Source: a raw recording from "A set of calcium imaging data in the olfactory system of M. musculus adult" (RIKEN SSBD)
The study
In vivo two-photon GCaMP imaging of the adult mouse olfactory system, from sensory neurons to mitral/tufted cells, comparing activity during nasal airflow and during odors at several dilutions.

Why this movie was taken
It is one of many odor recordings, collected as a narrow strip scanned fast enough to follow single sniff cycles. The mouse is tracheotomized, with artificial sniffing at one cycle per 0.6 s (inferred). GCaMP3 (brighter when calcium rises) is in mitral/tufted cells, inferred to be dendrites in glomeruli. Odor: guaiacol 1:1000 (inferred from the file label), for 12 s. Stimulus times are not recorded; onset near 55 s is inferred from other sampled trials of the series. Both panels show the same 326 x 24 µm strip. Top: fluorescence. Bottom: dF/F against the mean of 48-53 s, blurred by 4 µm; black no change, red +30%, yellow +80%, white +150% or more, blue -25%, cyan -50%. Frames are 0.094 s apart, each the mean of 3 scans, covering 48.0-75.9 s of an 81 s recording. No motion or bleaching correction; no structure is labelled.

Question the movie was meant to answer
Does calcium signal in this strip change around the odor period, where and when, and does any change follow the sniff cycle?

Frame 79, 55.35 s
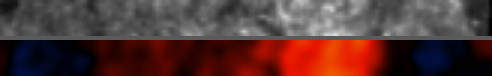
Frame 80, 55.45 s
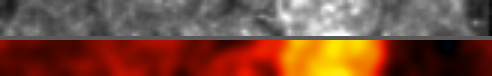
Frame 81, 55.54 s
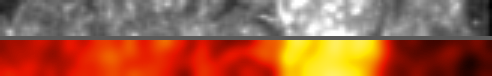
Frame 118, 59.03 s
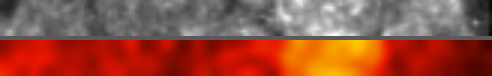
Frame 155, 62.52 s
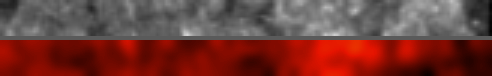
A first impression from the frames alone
Odor pulls apart glomeruli that pulsed together with airflow: one fires earlier in the sniff, its neighbour later, the far end barely moves. The notes measure the strong glomerulus peaking about 0.1 s early and its neighbour about 0.07 s late against the pre-odor beat, and the same shifts recur in three other trials. The frames show the staggering: at 63.93 s the strong glomerulus is near peak while the adjacent end is in its trough, and at 67.23 s the adjacent end is high as the strong one empties. Opposite shifts in touching glomeruli exclude a common delay in odor delivery. Inference: strong receptor drive reaches threshold earlier, while weak drive or lateral inhibition delays the neighbour. Phase could then carry odor information against the airflow rhythm. The delayed shift is smaller than one 0.094 s frame, so it depends on averaging many cycles.

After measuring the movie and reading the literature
Odor makes neighboring smell relays pulse out of step
In 4 of 4 recordings of one spot in a mouse's smell center, two touching patches that pulsed together with each puff of clean air came apart when an odor arrived, one pulsing earlier and its neighbor later, until they were more than a quarter of a cycle apart.

What could not be tested comes first. The airflow was not recorded, so timing against the sniff rests on an assumed constant 0.600 s cycle. There are no receptor-axon recordings, drug tests, other odors or full-rate scans. The evidence is four trials of one field.

Before odor, three glomerulus-like regions pulse within 13 ms of one another on average. During guaiacol they separate. The region touching the strong one lags it by 161-172 ms, more than a quarter of a cycle, in 4 of 4 trials and 64 of 64 non-overlapping cycles, against 16 of 40 before odor. This comparison needs no external clock. The change in phase falls sharply at the border between the two regions. Against the assumed clock the strong region moves 66-79 ms early and its neighbor 95-111 ms late. Both directions survive any cycle length from 0.599 to 0.603 s, but the sizes do not, and the far end's 40 ms delay can vanish.

Processing did not make the separation. Frames average three scans, but simulated fixed-phase pulses with that averaging, indicator smoothing and simple saturation shift by at most 12 ms, and in the wrong direction for the strong region. Undoing the display curve changes nothing beyond 1 ms. Leaked light would hide the neighbor's delay, a dark strip shows almost no detector undershoot, and rhythmic motion is a fraction of a pixel. The file is an excerpt ending at 75.9 s, so recovery cannot be followed. The strong region's pulse also changes shape.

The cause is inferred. A large early odor component fits the advance. The neighbor's change lies half a cycle from the strong region's response, as expected if early activity suppressed its first phase. Three facts weigh against that: no clear dip appears at odor onset in any trial, two trials rise slightly instead, and the lag continues when the strong region is nearly silent. Later receptor input would look the same. Lateral inhibition is therefore one candidate, at about 35%.

The finding is ordinary for this dataset. The nearest paper I opened, PMC12506969, states that the 2017 study I infer as the source found odor-evoked phase shifts of airflow-driven glomerular oscillations, lost without mechanical input. I could not open that study. What might remain is the lag between neighbor and far end that outlasts odor by at least 7 s (39 of 44 cycles); residual odor is not excluded.

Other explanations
1. Clock or airflow step, or cycle-length error. Cannot create the R-S lag (64 of 64 cycles). It can create L's +40 ms: at 0.602 s L moves +6 to +11 ms. About 35% that L's shift is of this kind; under 2% for the R-S separation.
2. GCaMP3 nonlinearity or pulse shape. Simulated fixed-phase pulses growing 4-fold, with 3-scan averaging and tau 0.15-0.5 s, give spurious shifts of only 0-12 ms, and late, not early. R's four landmarks move equally; S's shape does change. Under 5% for the separation. Only simple saturation models were tried.
3. Optical bleed. Subtracting 5-30% of S makes R's delay larger. Excluded as the cause.
4. Detector undershoot. Dark edge: added amplitude 0.0007-0.0035 in odor against 0.036-0.065 in R; 0.0023-0.0042 after odor against 0.031-0.050. The gap beside S follows S in phase. Under 5%.
5. Motion. Apparent x displacement at 0.6 s is 0.07-0.2 enlarged px, plus a slow 0.5-0.9 px offset during and after odor; both may be brightness-driven. y at most 0.02 px. Under 5%.
6. Receptor neurons themselves firing at different phases for odor and airflow, with no bulb inhibition: about 40% for the R delay. Not testable here.

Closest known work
Nearest paper opened: PMC12506969 (passages read), which reports Iwata et al. 2017 as finding odor-evoked phase shifts of airflow-driven mitral/tufted oscillations. Same: the phenomenon. Its own topic is airflow discrimination. Left as possibly new: opposite shifts in touching glomeruli and a lag that outlasts odor, neither checked against the 2017 paper (not opened).

PMC7378796 (passages read): states that mitral cells use phase advance during excitatory responses. Same direction as S; cell-level, no delayed neighbor.

PMC6597857 (passages read): artificial inhalation with GCaMP6f; mitral/tufted latencies more diverse than sensory input explains. No shift against an airflow rhythm in the passages read.

PMC12236928 (passages read): odor-evoked lateral inhibition from early-responding glomeruli limits later mitral/tufted responses in the sniff. Supports inhibition; different method.

PMC8059884, PMC8578712 (abstracts only): temporal diversity is already present in glutamatergic drive, a rival to inhibition.

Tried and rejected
Region-by-region free periods (0.597-0.606 s) biased extrapolated phase, so 0.600 s was fixed and then varied. Display gamma: changes shifts by at most 1 ms. Shift caused by R's brightness: inconsistent (r 0.44 before odor, -0.23 during). Inhibitory dip in R at onset: none clear in 4 trials, while the same trace shows R's later rise. Middle regions: ML +19 to +35 ms and M2 -3 to +13 ms in odor, weak and variable, so not every region shifts clearly. The gap left of S is already early before odor, so "together" applies to S, R and L only. Duplicates: none; saturation: at most 0.8% of pixels.

